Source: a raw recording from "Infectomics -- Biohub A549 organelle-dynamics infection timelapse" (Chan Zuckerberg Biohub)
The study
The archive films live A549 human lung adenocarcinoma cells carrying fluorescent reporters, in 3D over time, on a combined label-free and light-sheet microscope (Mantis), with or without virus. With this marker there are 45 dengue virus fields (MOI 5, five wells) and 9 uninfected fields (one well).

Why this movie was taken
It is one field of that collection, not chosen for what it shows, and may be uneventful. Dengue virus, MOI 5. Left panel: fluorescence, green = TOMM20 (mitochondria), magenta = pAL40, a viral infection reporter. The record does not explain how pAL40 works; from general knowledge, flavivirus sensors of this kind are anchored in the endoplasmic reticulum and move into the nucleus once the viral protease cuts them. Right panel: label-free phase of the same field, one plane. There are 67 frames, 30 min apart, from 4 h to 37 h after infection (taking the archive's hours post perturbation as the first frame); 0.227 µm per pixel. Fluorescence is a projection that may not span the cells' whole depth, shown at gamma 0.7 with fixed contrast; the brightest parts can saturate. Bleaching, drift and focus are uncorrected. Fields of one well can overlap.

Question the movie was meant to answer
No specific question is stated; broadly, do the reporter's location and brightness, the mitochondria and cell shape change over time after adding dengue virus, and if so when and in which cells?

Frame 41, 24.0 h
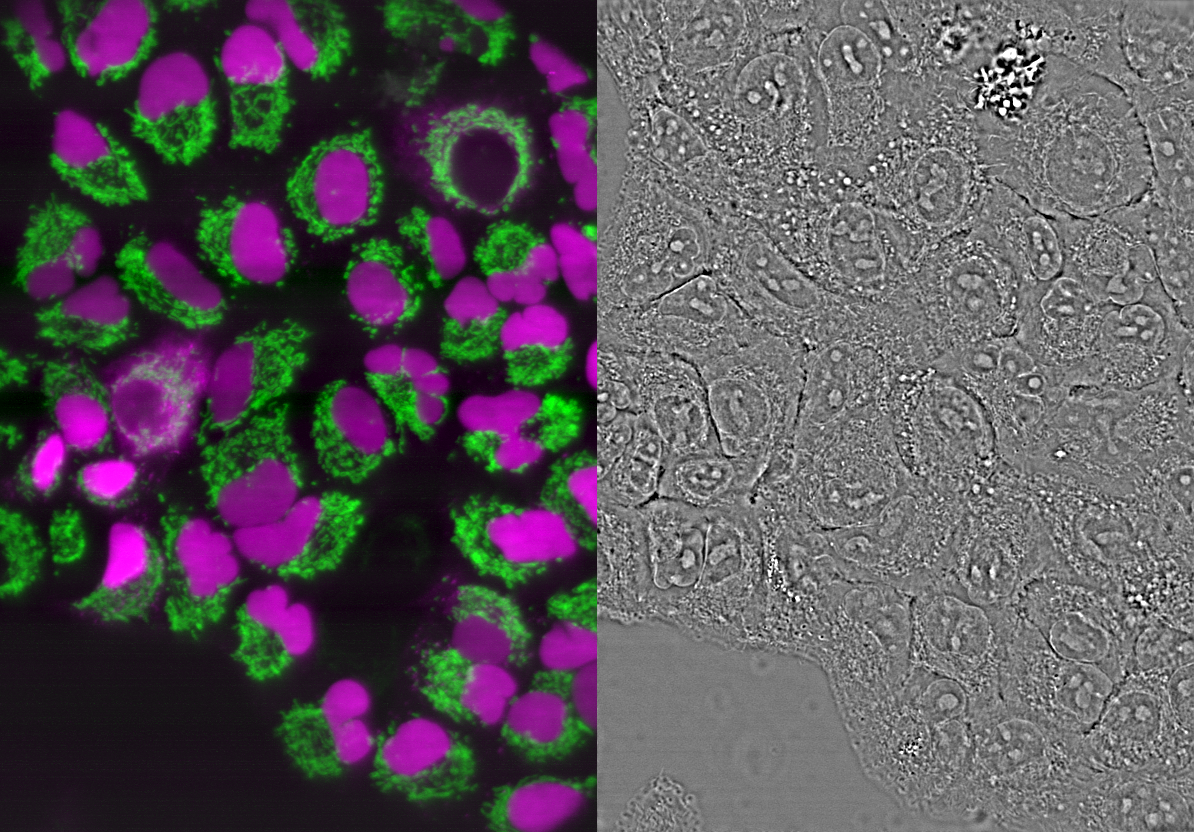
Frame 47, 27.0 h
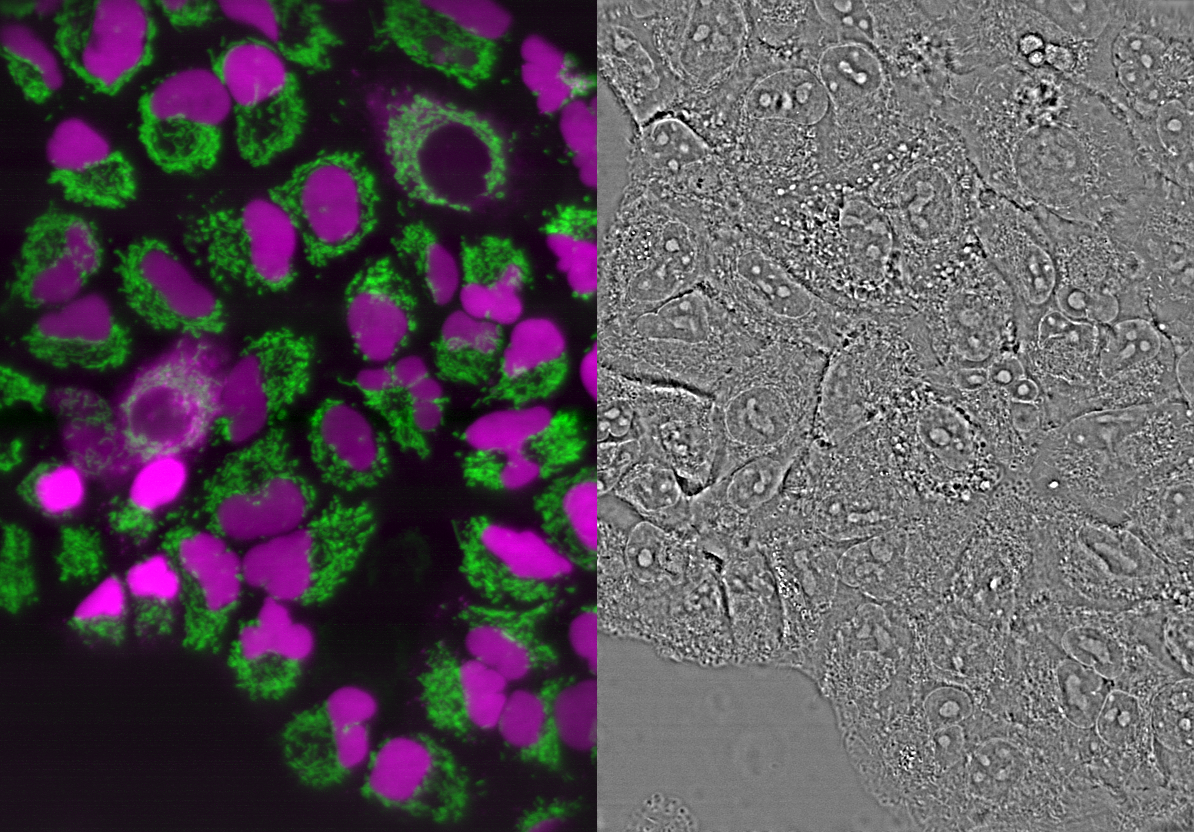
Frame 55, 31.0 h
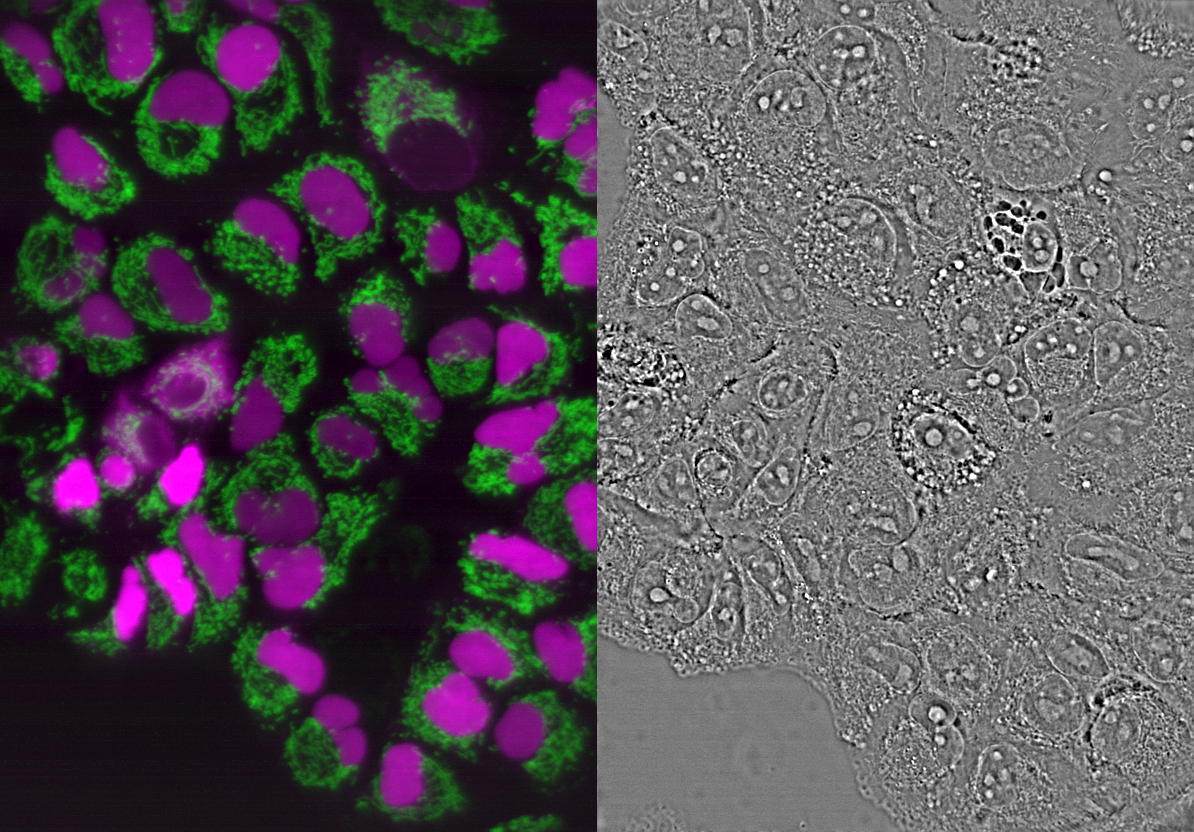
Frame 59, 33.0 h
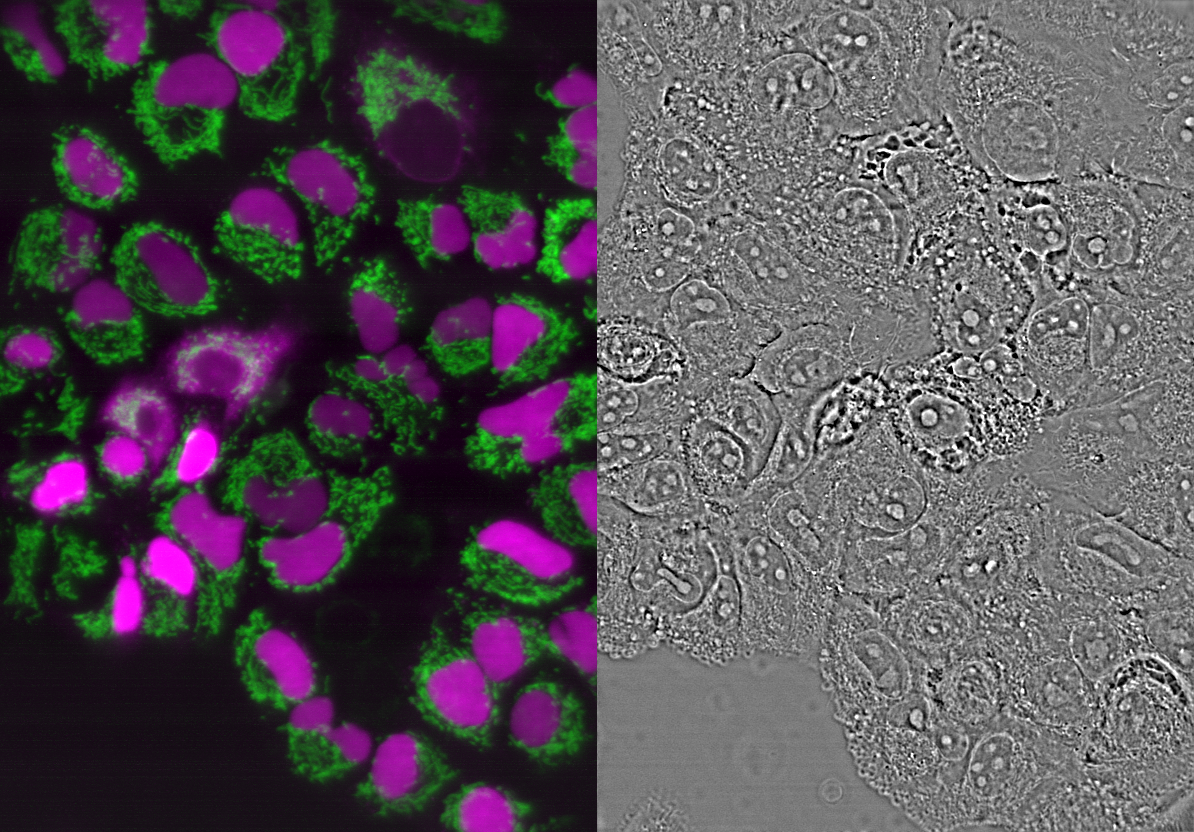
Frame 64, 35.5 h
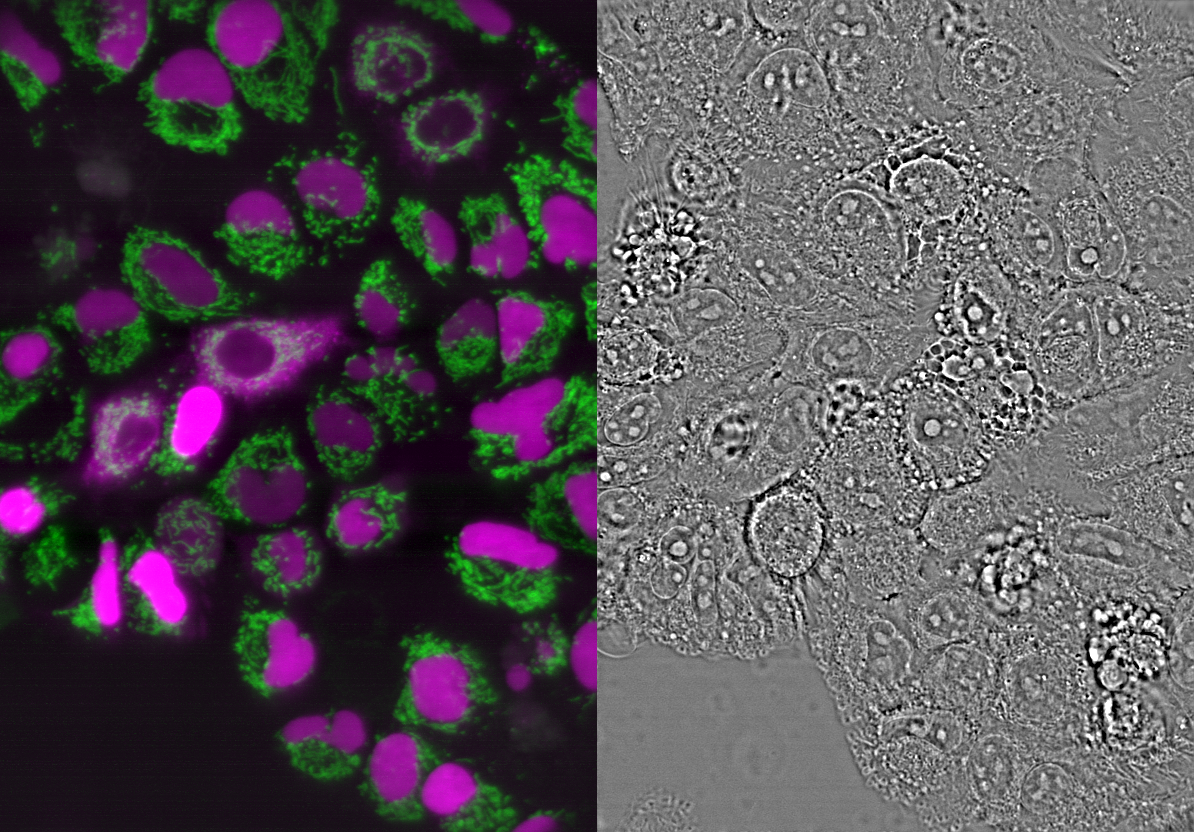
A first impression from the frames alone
Mitochondria compact into a ball beside the nucleus about 4 h before this cell dies. Until about 26.5 h this cell's mitochondria fan out beside its nucleus. From 27-27.5 h TOMM20 forms a compact round mass beside a fairly dim pAL40-filled nucleus, and stays that way to 31 h. The cell then shrinks and blebs at 31.5 h. Phase shows retracting edges around it by 28.5 h. The notes call its mitochondria networked before death, so this may be a missed early sign. Inference: collapse along microtubules, loss of spreading or ER remodelling could gather the mitochondria. Squeezing by the holdout dividing next to it is a mundane alternative. It is one cell.

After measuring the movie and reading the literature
Mitochondrial ball is no general death sign
In one dengue-exposed cell the mitochondria did round up beside the nucleus in the hours before it died, but only 2 of 11 measured dying cells showed such a ball, and three cells that lived to the end of filming, one of them uninfected, carried one for hours.

What could not be tested comes first: there is no 3D stack, membrane marker, caspase or potential dye, and no clear uninfected death, so cause and virus dependence stay open.

The flagged cell lies beside the bright reporter-retaining 'holdout'. It is intact at 31.0 h and blebbed at 31.5 h. Its mitochondria do become rounder: the TOMM20 mass goes from eccentricity 0.88, solidity 0.63 at 24.5 h to 0.58, 0.93 at 28.5 h, and an automatic survey picks it as the only ball of 30 masses at that frame. Rounding begins by 24.5-26.5 h. It is hardly compaction: area dips 10-20% and partly recovers, the mass does not brighten, and some mitochondria remain across the nucleus. Because the projection may not span the cell, a taller or squeezed cell could account for part of this.

As a death sign the ball fails. Only 2 of 11 measured deaths in four dengue fields show it, this cell and K in B4; the other nine have no ball-like frame in the hours before blebbing. Three cells alive at the end carry one: in B3 for 9 of 18 frames, in B4 for 15 of 22, and in an uninfected field for 25 of 38. These are the first reader's own refutation criteria. The deaths were chosen by eye and the survey misses some frames, so the fraction is approximate.

The 'retracting edges' are a transient rim of dark vacuoles or gaps from 27 to 29 h, gone for 2 h before death. K shows rim vacuoles and rounding too. I infer that shape change in this episode rounded an already one-sided cap, about 60% likely. Evidence against my reading: rounding started before the rim and outlasted it; vacuolating survivors V1 and V2 never met the ball criterion; other vacuolating cells keep threaded mitochondria. The two cells with both features died and the two measured with vacuoles alone lived, which leaves a small opening for the original idea, on four cells.

The holdout's division is not the main cause on timing: rounding was complete at 28.5 h, before it rounded at 29 h, though pressure may contribute.

The record contains no results. The nearest opened paper describes RSV-driven one-sided mitochondrial clustering in A549 cells; dengue effects on mitochondrial fusion and death, Zika vacuolation before death and transient BK-virus vacuolation are also in print. What is left is a two-cell description, not an established finding.

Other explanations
1. Early, death-linked mitochondrial collapse, about 12%. For: 2 of 11 deaths; and the only two cells measured with both vacuoles and a ball died (2 of 2), while vacuolating V1 and V2 without a ball survived. That contrast goes against my reading but rests on four cells. Against: 9 of 11 deaths without it and three long-lived balls; partial spreading at f52 and f55.
2. Squeezing by the neighbouring holdout, about 18% as main cause; may contribute. For: it presses on the nuclear side and shifts right at f46-50. Against: rounding starts by f42-46 and is complete at f50, before the holdout rounds (f51) and divides (f52); the rim also lies on the far side.
3. Projection, focus or segmentation alone, about 10%. A taller, squeezed cell would look rounder and smaller in a projection that may not span its depth, and field TOMM20 dims near f48. Against: two segmentations agree and phase independently shows a changed cell outline.
4. Virus-driven MTOC-side clustering as in RSV: possible background tendency; an uninfected cell has the same geometry, so virus is not required.

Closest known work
Nearest: PMC6598784 (opened, passages read): RSV in A549 drives perinuclear then asymmetric MTOC-side mitochondrial clustering, seen live, dynein/microtubule dependent. Same: cell line, one-sided clustering. Differs: other virus, 8-24 h, population effect, not presented as a pre-death sign. Left as new here: only a two-cell description of rounding with rim vacuoles before death in dengue fields.
PMC4696832 (opened, passages read): dengue in A549 impairs mitochondrial fusion by cleaving mitofusins and promotes potential loss and death; MFN1 overexpression clumps mitochondria. Differs: no single-cell rounding before death in passages read.
PMC6971992 (opened, review passages): Zika ER-derived vacuoles then paraptosis-like death, citing Monel 2017 (not opened). Differs: here vacuoles can clear.
PMC11581322 (opened, passages read): transient vacuolation with BK polyomavirus, no gross cytopathic effect. Differs: virus, cell type, endo-lysosomal entry stage for the early wave.
PMC12469820 (opened, review passages): no ball described in them. PMC3610669 (HCV perinuclear clustering): not opened, search summary only.

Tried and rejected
Seeded watershed on the target leaked and was replaced by hand outlines. Phase-texture thresholds did not separate mitosis, vacuolation and death, so deaths were picked by eye: 11 is not a census. L60, LR (main) and E (A4) could not be tied to a TOMM20-positive cell; J (B4, small compact mass throughout, pAL40-dim) could not be measured by the nucleus-based survey and is left out, and could count for the claim. My first tally (8 of 11 by eye, with J) is replaced by the measurement in a check (9 of 11 without a ball; G now measured as no ball although its whole cell shrank). The survey flickers, clips cells (e.g. areas of 40-110 um2 in R64 and F) and so may miss balls; by eye those cells also showed none. It flags 85 of 3,006 cell-frames, including edge or split masses. Uninfected nuclei are dark in pAL40, so the uninfected ball was measured by plain thresholding (0.15), not the same pipeline. Honeycomb vacuoles were not seen in two uninfected fields at 3-frame sampling.

